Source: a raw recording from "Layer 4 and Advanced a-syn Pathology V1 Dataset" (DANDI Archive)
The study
Alpha-synuclein preformed fibrils, which seed Lewy-like aggregates, were injected into mouse primary visual cortex (V1). Neuronal calcium was then imaged in vivo, in layer 4 at 3-6 months and in another mouse line at an advanced stage of pathology.

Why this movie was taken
It is one of many runs collected to follow V1 activity after injection; it was not chosen for what it shows and may be uneventful. It is a visual stimulation run (labelled DG, read as drifting gratings) in a live Scnn1a-Cre:GCaMP8s mouse, 3 months after injection. Fibril or control injection is not stated, and stimulus times are not stored. Two-photon GCaMP8s, mainly in layer 4 excitatory neurons, brightens when they fire; it does not label aggregates. Left: fluorescence, fixed contrast. Right: same field, dF/F above each pixel's 30th percentile in the clip, 0% (black) to +68% (white); fine speckle is noise, embossed edges are motion. Imaged at 10 Hz, four raw frames averaged per movie frame (0.4 s); 150 frames, 0-59.6 s, excerpted from 1500 raw frames. Rigidly aligned and smoothed; bleaching not corrected. Scale not recorded; the view may be rotated or mirrored.

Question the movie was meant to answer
Does calcium fluorescence change in this field during the run, and if so where, when and how strongly?

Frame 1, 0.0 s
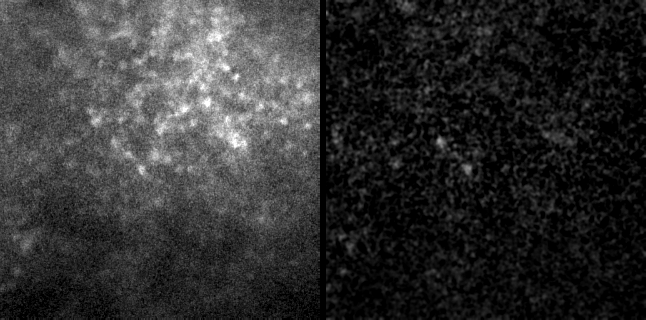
The field holds layer 4 excitatory neurons of mouse V1, the main cortical recipients of visual input from the thalamus. When such a neuron fires, calcium enters through voltage-gated channels and binds GCaMP8s, which brightens within tens of milliseconds and fades over a few hundred, so each 0.4 s frame pools spikes rather than resolving them. In mouse V1 generally, drifting gratings drive sparse subsets of cells according to orientation, direction and retinal position. The run probes whether such responses persist three months after injection; in other work, fibril-seeded alpha-synuclein aggregates can disturb synapses and excitability, but neither aggregates nor this animal's treatment can be read from the image.

At the start, the population is mostly quiet. Labelled cells crowd one part of the field as small bright bodies over a neuropil haze, while the darker region probably has weaker expression or poorer optical access, so its silence is less informative. Two compact, cell-sized spots at the edge of the cluster stand moderately above their own baselines, each matching a labelled body, which suggests two neurons recently fired. A fainter, broader rise overlies the brightest clump. Whether a grating is on is unknown, so this activity could be evoked or spontaneous.

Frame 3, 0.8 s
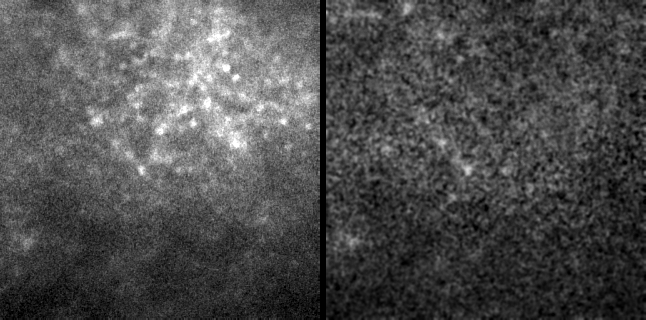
The labelled network is shifting from near-quiet to a shared, low-level rise in calcium signal. Over 0.8 s GCaMP8s fluorescence climbs in two steps across the whole field, from about 4 to 19% above baseline, and the fractional rise is as large in the dark region as in the crowded cell cluster. Most of this signal lies between cell bodies, so it probably comes from dendrites and local axons of layer 4 neurons, plus out-of-focus cells, receiving and passing on common input. In other work, V1 neuropil follows gratings and also fluctuates coherently over at least 200 µm (PMC5519560), so either a grating response or a spontaneous, arousal-linked change could look like this. Stray stimulus light fits less well, because it should raise dF/F most where baseline is dimmest.

Both early active neurons stay above this rising background, one about as strongly as at the start and the other somewhat weaker, so both probably keep some calcium elevated. A faint labelled patch near the dim region also rises by 0.4 s and stays up, so that territory is not wholly silent.

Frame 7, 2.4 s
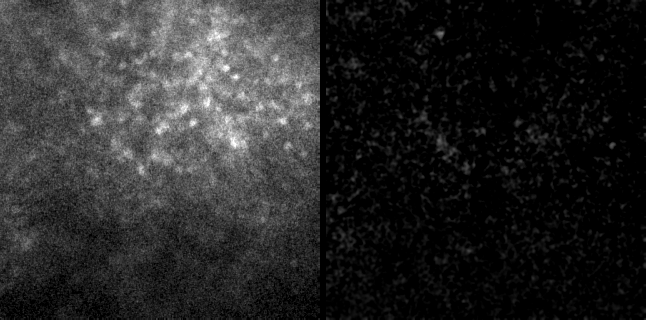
The shared calcium elevation does not last. It eases by 1.2 s, partly recovers by 2.0 s, then falls by about 17 points to baseline across nearly the whole field in one 0.4 s step, in the poorly labelled region as much as in the cluster. Labelled bodies lose far less of their contrast than the haze loses brightness, and they do not sharpen, so the change sits mainly in the diffuse signal between cells. A drop in neuropil calcium, with out-of-focus cells contributing, is therefore a better fit than the plane moving into focus. GCaMP8s can decay quickly enough for much of this, but a fall this complete in one step still leaves a non-neural contribution possible.

Local activity is more convincing as firing. The neuron nearer the dark region fades between 1.2 and 1.6 s, before the collapse, consistent with its spiking slowing. The other neuron active at the start, which had weakened, peaks again at 2.0 s and remains slightly raised at 2.4 s, so it probably fired a second, modest burst. Neither can be tied to a grating.

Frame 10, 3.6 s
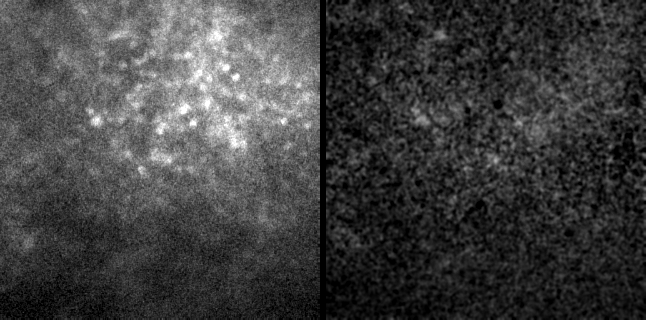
The labelled network stays near baseline through 2.8 s, then the shared signal returns, faintly by 3.2 s and clearly by 3.6 s. It rises about 12% across cell bodies and neuropil, in the dark region as much as in the crowded cluster. Layer 4 cells and their processes could be receiving renewed common input, evoked or arousal-linked. Small bodies at the cluster's margin become harder to see, but mainly because the haze around them brightens while their own contrast holds. A few compact spots stay dark within the brightened haze, as expected of cells that do not share in a neuropil rise, although a slight shift of the tissue could also place them there.

A few labelled spots stand slightly above this background: one or two at the cluster's outer edge and another along its border with the dark region. They may be neurons firing modestly, but their excess is only about 20% and each is newly raised, so persistence is untested.

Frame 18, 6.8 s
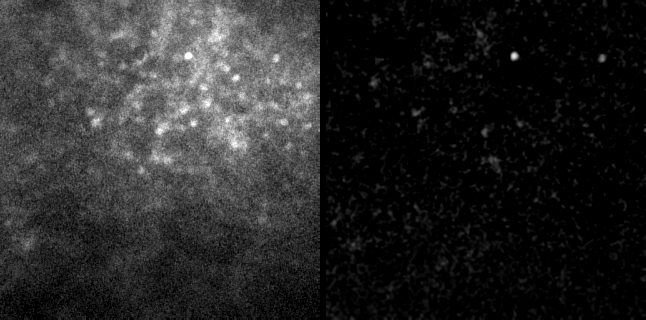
Two neurons now fire clearly against a shared background that rises and then falls. Between 6.0 and 6.4 s a compact, cell-sized body inside the cluster jumps to roughly 65% above its baseline, and a second, near the cluster's outer side, rises to perhaps half to two thirds of that. Both stay up at 6.8 s while nearly everything around them drops to baseline. Because they brightened before that drop and outlast it, a spike burst with calcium entry at the soma fits better than refocusing, especially for the stronger cell; whether a grating drove it is unknown.

Earlier, at 4.0 s, seven or so small bodies across the cluster rose together above the shared elevation, then mostly faded by 5.6 s, probably modest firing in several cells at once.

The field-wide drop at 6.8 s again takes about 0.4 s and is as deep in the poorly labelled region as in the cluster, repeating the 2.4 s collapse. The labelled bodies keep their contrast while the haze between them dims, so the fall again lies in the diffuse signal, probably neuropil and out-of-focus cells, and does not need the whole population to stop firing or the tissue to shift.

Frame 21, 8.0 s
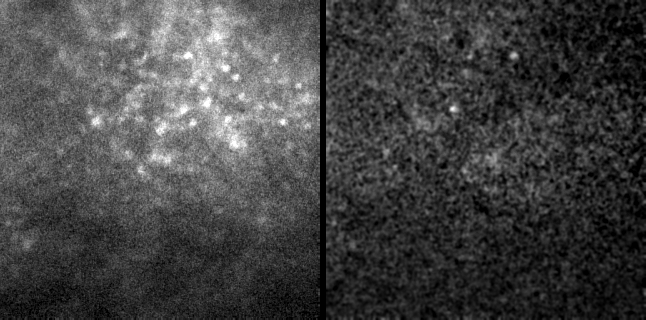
Firing passes from one small set of neurons to another as the shared signal climbs back. The strong cell inside the cluster dims steadily from 6.8 to 8.0 s but stays slightly above its surroundings, while its weaker partner is lost in the background by 7.6 s. This fits spiking that tapers off while calcium is cleared from the soma and unbinds from GCaMP8s. In another part of the cluster, a faint patch at 7.2 s sharpens into a compact, cell-sized spot at 7.6 s and persists at 8.0 s, roughly 60% above baseline. The same place rose more weakly with several others at 4.0 to 5.6 s, so this is probably a neuron firing again, more strongly, although its changing shape allows some contribution from motion.

The field-wide rise builds over about 1.2 s, slower than the preceding drop, and as before includes the poorly labelled region in proportion. A broader increase over a bright clump may contain real neuropil or multi-cell activity. Such uniform spread fits neuropil input shared over the whole field, but it does not by itself separate calcium from other slow brightness changes.

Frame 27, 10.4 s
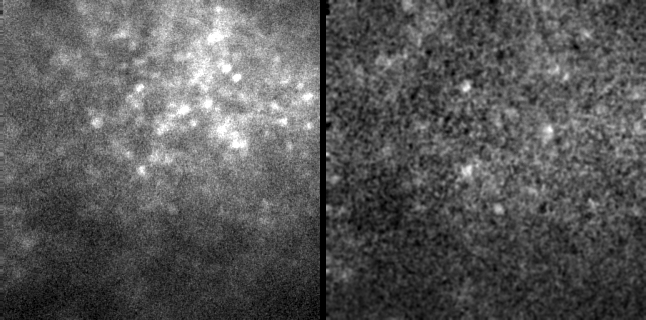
Activity moves outward from the central cluster, then a different set of cells brightens within it. The strong cell of 6.8 s is nearly lost by 9.2 s, and the compact spot of 7.6 s dips at 8.4 s, recovers at 8.8 s and is gone by 9.2 s, so its second burst lasted about a second. At 9.2 s a pair of adjoining spots outside the cluster and several labelled patches nearer the dark region brighten together. The pair stays up through 10.0 s while the shared signal halves, from about 20 to 10%, which fits sustained firing in one or two outlying neurons. The other patches fade sooner, so their rise is less certain.

By 10.4 s the shared signal jumps in one step to its highest level so far, about 24%, and about four cell-sized spots stand out in and around the cluster, roughly 50% above baseline. One is the neuron nearer the dark region that was active in the first second, now firing again. They could be recruited by common input. However, other bodies dim in the same step and a blank strip opens at the field's margin, showing that alignment corrected a lateral shift. Movement therefore probably explains part of this change; cells that stay bright would make the stronger case for firing.

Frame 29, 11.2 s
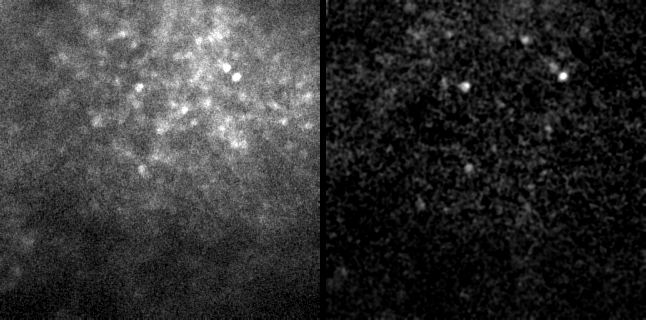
Three of the four neurons that appeared at 10.4 s pass the persistence test, and another neuron fires strongly. One body at the cluster's margin stays bright through 11.2 s while the shared signal falls to near baseline around it, so sustained spiking is likely. A second, near the dark region, also holds most of its excess through the drop. A third, in the bright part of the cluster, weakens but remains above its surroundings. Only the fourth vanishes by 11.2 s, leaving brief firing or movement as explanations.

Meanwhile, one of two adjacent bright cells in the cluster climbs in steps from a faint rise to about the top of the display range, roughly 65% or more above baseline, while its neighbour rises about half as far and falls back. Growth against a falling background fits a building spike burst with somatic calcium entry. A further compact spot emerges at 11.2 s and has yet to show that it lasts.

The field-wide fall again includes poorly labelled tissue. Labelled bodies lose no contrast as the haze dims, so it probably reflects neuropil and out-of-focus signal more than a change in focus or illumination.

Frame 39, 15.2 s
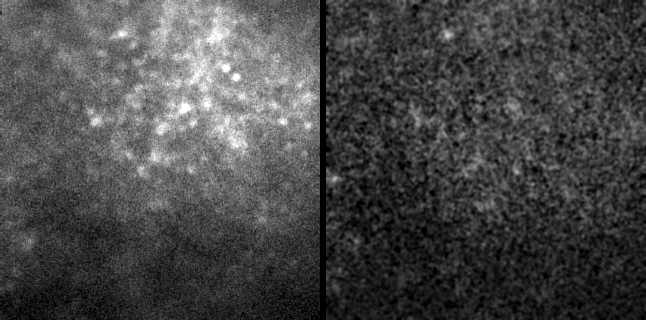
The small active ensemble winds down together, leaving the network nearly quiet before the shared signal returns. The strong cell of the adjacent pair, the cluster-margin neuron and the cell near the dark region stay up through 12.4 s while weakening, and are nearly at baseline by 13.2 s. GCaMP8s usually decays faster than this, so spiking probably tapered as common drive waned; grating offset is possible but untested. The pair remains sharply visible in fluorescence, so falling calcium explains the strong cell's decline better than lost focus. The margin cell's body nearly disappears, so for it a local shift in depth remains possible.

Two or three other cluster cells rise modestly at 12.0 s and fade soon after. A small labelled structure deep in the dark region brightens at 11.6 s, is strongest at 12.0 to 12.8 s and fades by 13.6 s, so at least one element there is probably active.

The shared rise returns at 14.0 s, dips, then strengthens by 15.2 s with few distinct cells. One labelled body at the outer edge exceeds it at both 14.8 and 15.2 s, which favours firing over a one-frame fluctuation.

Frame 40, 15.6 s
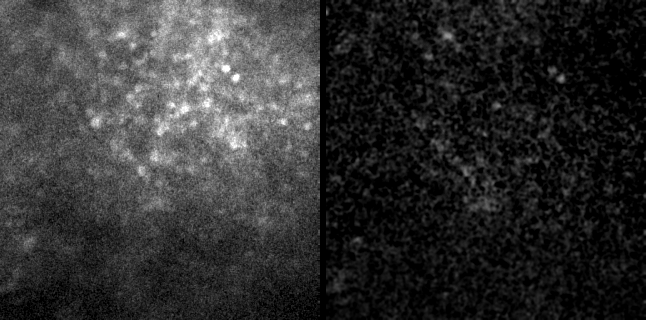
The shared signal collapses again within 0.4 s, and the layer 4 network returns to near baseline with only a few cells standing out. The fall is similar in proportion everywhere, from about 17 to 4% in the well-labelled cluster and from 14 to 5% in the dark region. Labelled bodies keep their contrast as the haze between them dims, so a small body that comes into view inside the cluster is probably uncovered by the fading haze and not refocused. That pattern fits a drop in neuropil and out-of-focus calcium, although its cause is not recorded.

The outer-edge neuron already raised at 14.8 and 15.2 s survives the drop, only slightly weaker, which makes a genuine burst more likely. Both members of the adjacent pair now sit modestly above baseline, perhaps 20-30%, where the previous frame showed little distinct rise; renewed light firing is possible, though much of this excess may simply be uncovered by the fading haze. A labelled patch in the dark region also stays slightly raised, so its activity looks independent of the collapse.

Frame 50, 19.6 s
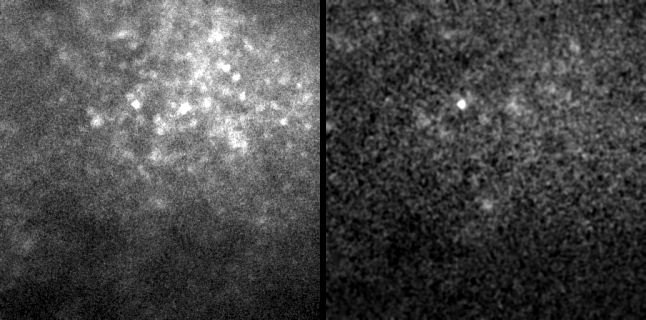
After about three seconds of near silence, one layer 4 neuron fires strongly as the shared signal returns. By 16.4 s the outer-edge neuron, the adjacent pair and the dark-region patch have all sunk to about baseline, so their activity at 15.6 s was brief. The pair stays sharp in fluorescence, making reduced firing likelier than lost focus. A faint shared rise at 17.2 to 17.6 s is gone by 18.4 s and recruits no clear cell.

Between 18.8 and 19.6 s, a compact body inside the cluster goes from no distinct rise to the top of the display range, roughly 65% or more above baseline. It is already well up at 19.2 s, before the surrounding tissue brightens, and far exceeds that later increase, so a spike burst with somatic calcium entry is likely. The accompanying shared rise arrives in one step at 19.6 s and is stronger in the labelled territory, about 19% against 12% in the dark region, with fainter patches over a bright clump and near the dark region. That difference supports real neuropil calcium, and common input could explain it. The burst's lead over the shared rise also shows that this cell did not simply follow the population.

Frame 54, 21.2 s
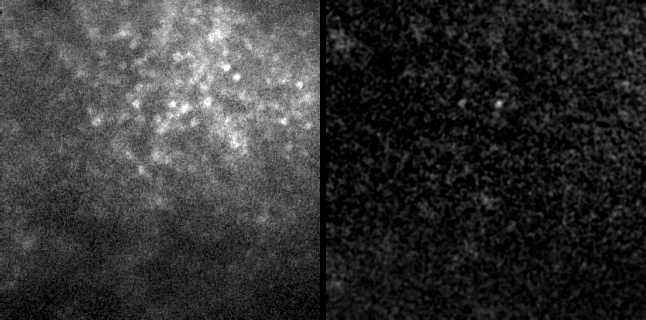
Firing passes from the strong neuron inside the cluster to a nearby one, while the shared signal lasts and then collapses. The first neuron stays at the top of the display range through 20.0 s, then fades in steps to a faint remnant by 21.2 s. That settles the persistence question from the last note in favour of a real burst, with spiking probably ending soon after 20.0 s as calcium was cleared.

The second neuron, beside the brightest clump, emerges faintly at 20.0 s, peaks near 20.8 s at very roughly 60% above baseline and weakens by 21.2 s. Because it climbs before the collapse and outlasts it, a separate burst is likely. The two cells may prefer different stimulus features or moments of the response, but the sequence does not show that one drove the other.

A patch near the dark region fades by 20.8 s. The shared signal eases in two steps, from about 18% at 20.4 s to 12% and then 5% at 21.2 s. Small bodies stand out more because the haze around them dims, so this looks more like waning neuropil signal than a change of depth.

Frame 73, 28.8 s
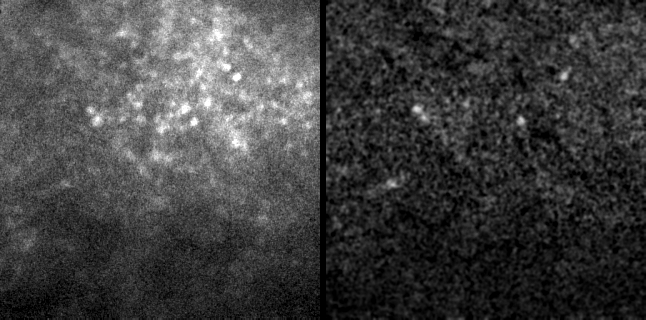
Layer 4 activity falls silent, then a small ensemble builds across two more swings of the shared signal. The neuron beside the brightest clump drops to near baseline by 22.4 s, then fires again as the field rises: it is visible at 23.6 s with several other small bodies and peaks at 24.0 s, roughly 55% above baseline and almost as strong as at 20.8 s, while the shared signal is already easing. One cell thus bursts twice about three seconds apart.

One member of the adjacent pair is the clearest survivor. It stands out at 23.6 and 24.8 s, remains faintly up when the field collapses by 26.4 s, and strengthens through 28.8 s while its partner adds little. Spiking that continues or repeats fits better than focus, which should affect both neighbours alike.

A second cluster cell, faint at 24.8 s and lost at 26.4 s, climbs from 27.6 to 28.8 s; its body is indistinct at the collapse, so focus may contribute. A third, near the pair, builds from 27.2 to a peak at 28.0 s and is gone by 28.4 s, a brief burst. Two adjoining outer-edge bodies brighten from faint to clear by 28.8 s, probably firing together. An elongated structure near the dark region, perhaps a soma with a process, appears at 28.4 s and holds at 28.8 s.

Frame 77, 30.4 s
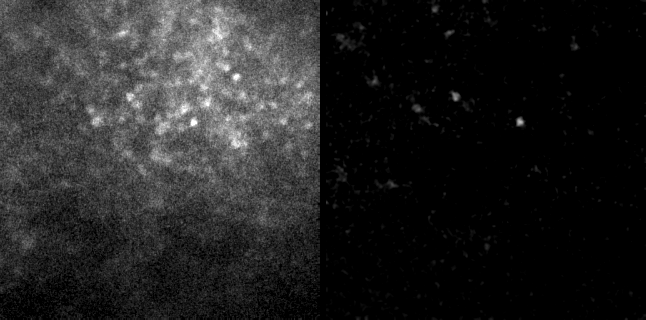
One layer 4 neuron now dominates the ensemble while the other cells wind down. The second cluster cell of the last note jumps from a moderate rise to the top of the display range by 29.2 s, holds through 29.6 s, then weakens but stays clearly raised at 30.4 s. Its early peak and survival of the new field-wide collapse favour a spike burst over the focus change I considered earlier, with the decline probably reflecting tapering spikes and calcium clearance.

The active member of the adjacent pair fades by 29.6-30.0 s although its body stays sharp, so its firing likely slowed. The outer-edge bodies also weaken. The structure near the dark region stays up through 29.6 s before fading, making brief activity likelier than a focus artefact.

A neuron between the outer edge and the cluster emerges at 29.6 s and outlasts the collapse, probably firing modestly. The shared signal eases from 17% at 29.2 s to 7% at 30.0 s before its abrupt fall below baseline at 30.4 s, with no loss of contrast in the labelled bodies, so waning neuropil input is the likelier reason.

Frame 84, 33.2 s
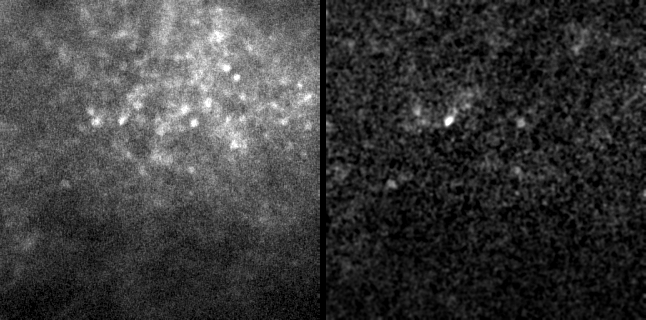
A new layer 4 neuron becomes the strongest active cell while the previously dominant one winds down after a second burst. The dominant cell fades to faint by 31.2 s, brightens sharply again at 31.6 s, while the shared signal is still near baseline, and peaks at 32.0 s at roughly 60%, then declines through 33.2 s. Its body stays sharp, and its excess over nearby tissue doubles to nearly that of the first burst, so this is renewed firing and not just a share in the field's rise.

The new cell lies between the outer-edge bodies and the cluster. It is faint at 32.4 s, clearer at 32.8 s and at the top of the display range by 33.2 s. It begins rising during a dip in the shared signal and grows far beyond the later field rise, favouring a building spike burst. However, its body was indistinct at 30.4 s, so a depth shift could contribute. A fainter band beside it may be a process or neighbouring cells.

The outer-edge pair stays modestly raised, and the structure near the dark region returns by 32.0 s and persists, supporting repeated activity there.

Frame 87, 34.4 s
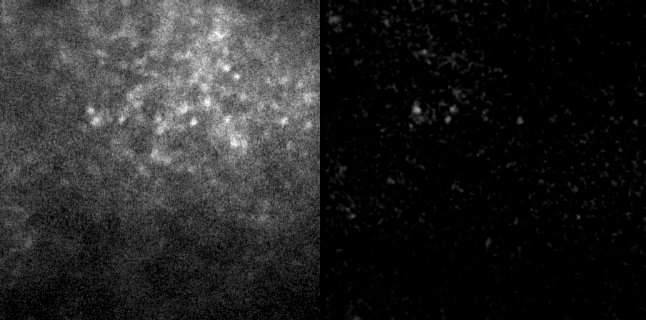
Firing appears to pass from the newly dominant layer 4 neuron to the outer-edge pair before the shared signal collapses. The dominant cell falls from the top of the display range to a modest rise by 33.6 s, then lingers weakly through 34.4 s. GCaMP8s can decay this fast once spikes stop, so its burst was probably brief. Its body also becomes less distinct, however, so tissue movement could have steepened the drop.

The outer-edge pair strengthens from 33.2 to 34.0 s, when both bodies stand out. One remains clear after the collapse while its partner nearly vanishes, so sustained firing is better supported for the first. The margin at 34.0 s shows that alignment corrected a shift, making the short streaks elsewhere doubtful as active processes.

The formerly dominant cluster cell stays faintly raised through 34.0 s and is barely visible after the collapse, and the structure near the dark region fades. The field-wide drop at 34.4 s again takes one step, about 12 points in cluster and dark region alike. Movement just beforehand leaves its cause less clear than for the earlier falls.

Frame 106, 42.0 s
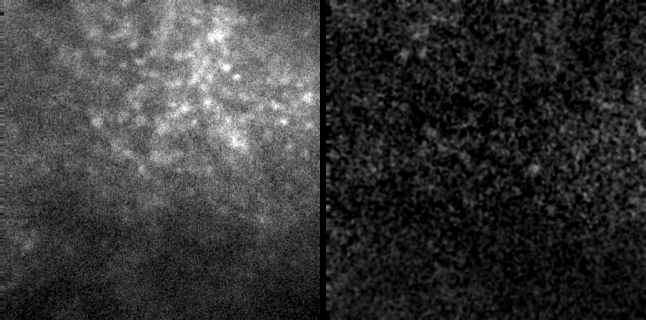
Two known layer 4 neurons fire again, then the network goes nearly silent before the shared signal returns without them. The formerly dominant cluster cell brightens again by 34.8 s, and at 35.6 s one member of the adjacent pair jumps up in a single step, so both then stand far above the recovered background. The cluster cell is lost in that background by 36.8 s, while the pair member weakens but remains visible until about 37.6 s, so its calcium probably fell more slowly. Its partner stays sharp without a matching rise, again favouring cell-specific spiking over focus.

By 37.2 s the small labelled body deep in the dark region that was active at about 12 s brightens again. It is past its peak but still visible at 38.4 s, when nearly the whole field is at or below baseline, and stays faintly raised through 40.8 s as the shared signal comes back. This second episode makes real firing there, independent of the cluster, more likely, although a body held in focus is possible.

By 42.0 s the common rise recruits only a few weak spots. Ragged alignment at the margin shows movement, so these are doubtful as responses.

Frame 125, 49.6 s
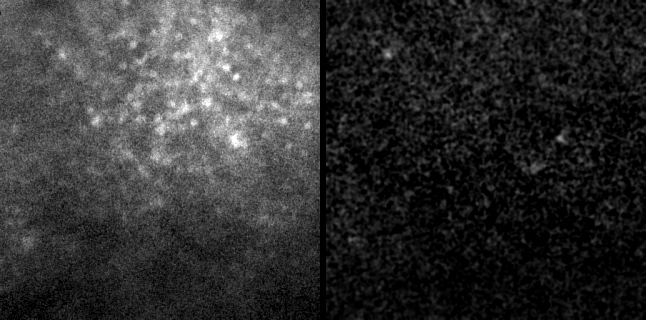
Two layer 4 neurons inside the cluster fire strongly together, the clearest paired response so far. One is the neuron that burst at 20.8 and 24.0 s; it jumps to the top of the display range by 42.4 s. The other, which with the first had risen weakly at 12.0 s, follows over the next 0.8 s and also reaches roughly 65% or more above baseline by 43.2 s. Several smaller bodies toward the outer edge rise with them. Both neurons stay high through the collapse of the shared signal at 44.4 s and until about 45.6 s, then fall together within about a second, leaving faint traces at 47.2 s. A plateau of about two seconds or more needs continuing spikes, since GCaMP8s alone would decay sooner, and the joint fall suggests that spiking stopped in both at about the same time. The overlap suggests common input, perhaps a grating, but the staggered onset and the lack of stimulus times leave that open.

One outer-edge neuron is intermittently raised from 43.2 to 49.6 s, and is lost during the deepest field-wide dip at 46.4 to 46.8 s, so it probably fires lightly and repeatedly. As the pair goes quiet, a body in the bright clump rises by 47.6 s, peaks at 48.4 s and weakens by 49.6 s, probably a separate brief burst.

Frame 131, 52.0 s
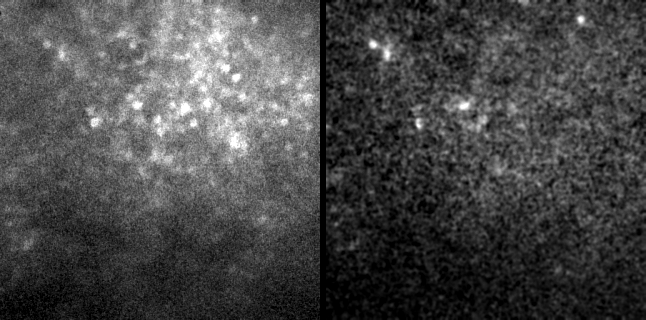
After about a second near silence, a scattered set of layer 4 neurons becomes active as the shared signal returns. The field sinks through 50.0 s to its lowest at 50.4-50.8 s, when almost no pixel exceeds baseline, and the bright-clump body and outer-edge neuron are nearly lost with it. Their earlier bursts were probably tapering, and the haze they sit in dims by about the same fraction in cluster and dark region.

One cell inside the cluster climbs from faint at 51.2 s to the top of the display range at 52.0 s, roughly 65% or more above baseline, about 40% of it beyond its surroundings. Its position matches the neuron that fired strongly at 19.6 s, so it has probably been recruited again. An isolated neuron beyond the cluster strengthens over the same frames and the outer-edge neuron returns. By 52.0 s a neighbour of the outer-edge neuron joins, as does the larger member of the adjoining outer-edge bodies that were active together at 28.8 and 34.0 s. Their excess over neighbouring tissue suggests firing, perhaps from common input; the cluster's haze also rises more than the dark region's, about 19% against 12%. Several of these bodies were indistinct at 49.6 s, so movement may contribute, and persistence is still untested for the latest two.

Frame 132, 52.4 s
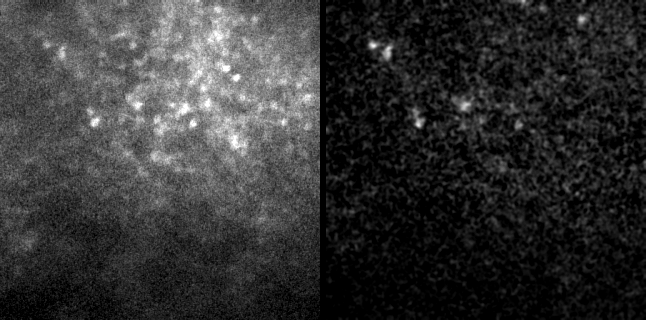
The small layer 4 ensemble keeps its calcium elevated while the shared signal collapses around it, so the persistence test set at 52.0 s is passed by every member. The outer-edge neuron and its neighbour, and the larger of the two adjoining outer-edge bodies, remain about 40-45% above their surroundings as the tissue drops from about 17 to 5% within 0.4 s. That makes real firing likelier than a share in the common rise. The small body touching the larger one is its partner from the earlier joint activity, now at most weakly raised, so firing in the two has come apart.

The strong cell inside the cluster and the isolated neuron beyond it both look dimmer, but most of that loss is the shared background. Their own excess only eases, from about 40 to 36% in each, so their spiking has at most slowed a little. The well-focused cluster neuron that dominated near 29 s now shows a weak rise, too small to call firing. The dark region drops too, and labelled bodies keep their contrast as the haze dims, so the collapse again lies mainly in the diffuse signal between cells.

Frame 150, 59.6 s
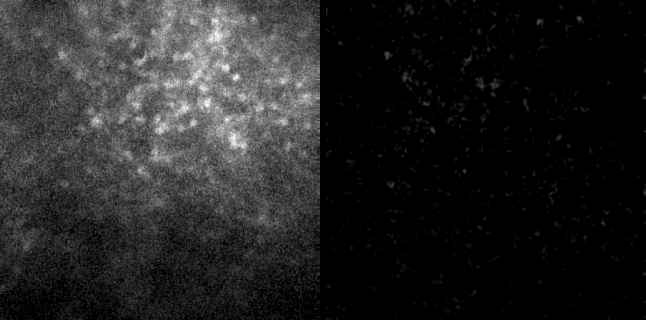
The active ensemble first strengthens, then winds down; one further neuron fires, and the layer 4 network ends the clip nearly silent. The larger outer-edge body and the neighbour of the outer-edge neuron reach their highest excess, about 50%, at 52.8 and 53.2 s. The outer-edge neuron itself has almost faded by 53.6 s while these two stay clear, and they are faint by 54.8 s. The strong cell inside the cluster holds until 53.2 s and then dims alongside them. Such a staggered decline over about two seconds fits spiking that tapers at different rates in each cell.

When the shared signal returns at 55.6 s, the cluster neuron that dominated near 29 s brightens, reaching 50-60% above baseline by 56.0 s. Its body was already in focus, so a further burst from this repeatedly active cell is likely; only a trace remains at 57.2 s. The isolated neuron beyond the cluster also strengthens, probably firing lightly again.

From 57.2 to 59.6 s almost every cell sits at or near baseline, apart from a weak return of the isolated neuron near 58.8 s. Reduced drive could explain this, but field brightness has drifted down by roughly 0.2% per second across the clip, so uncorrected bleaching may deepen the apparent silence.

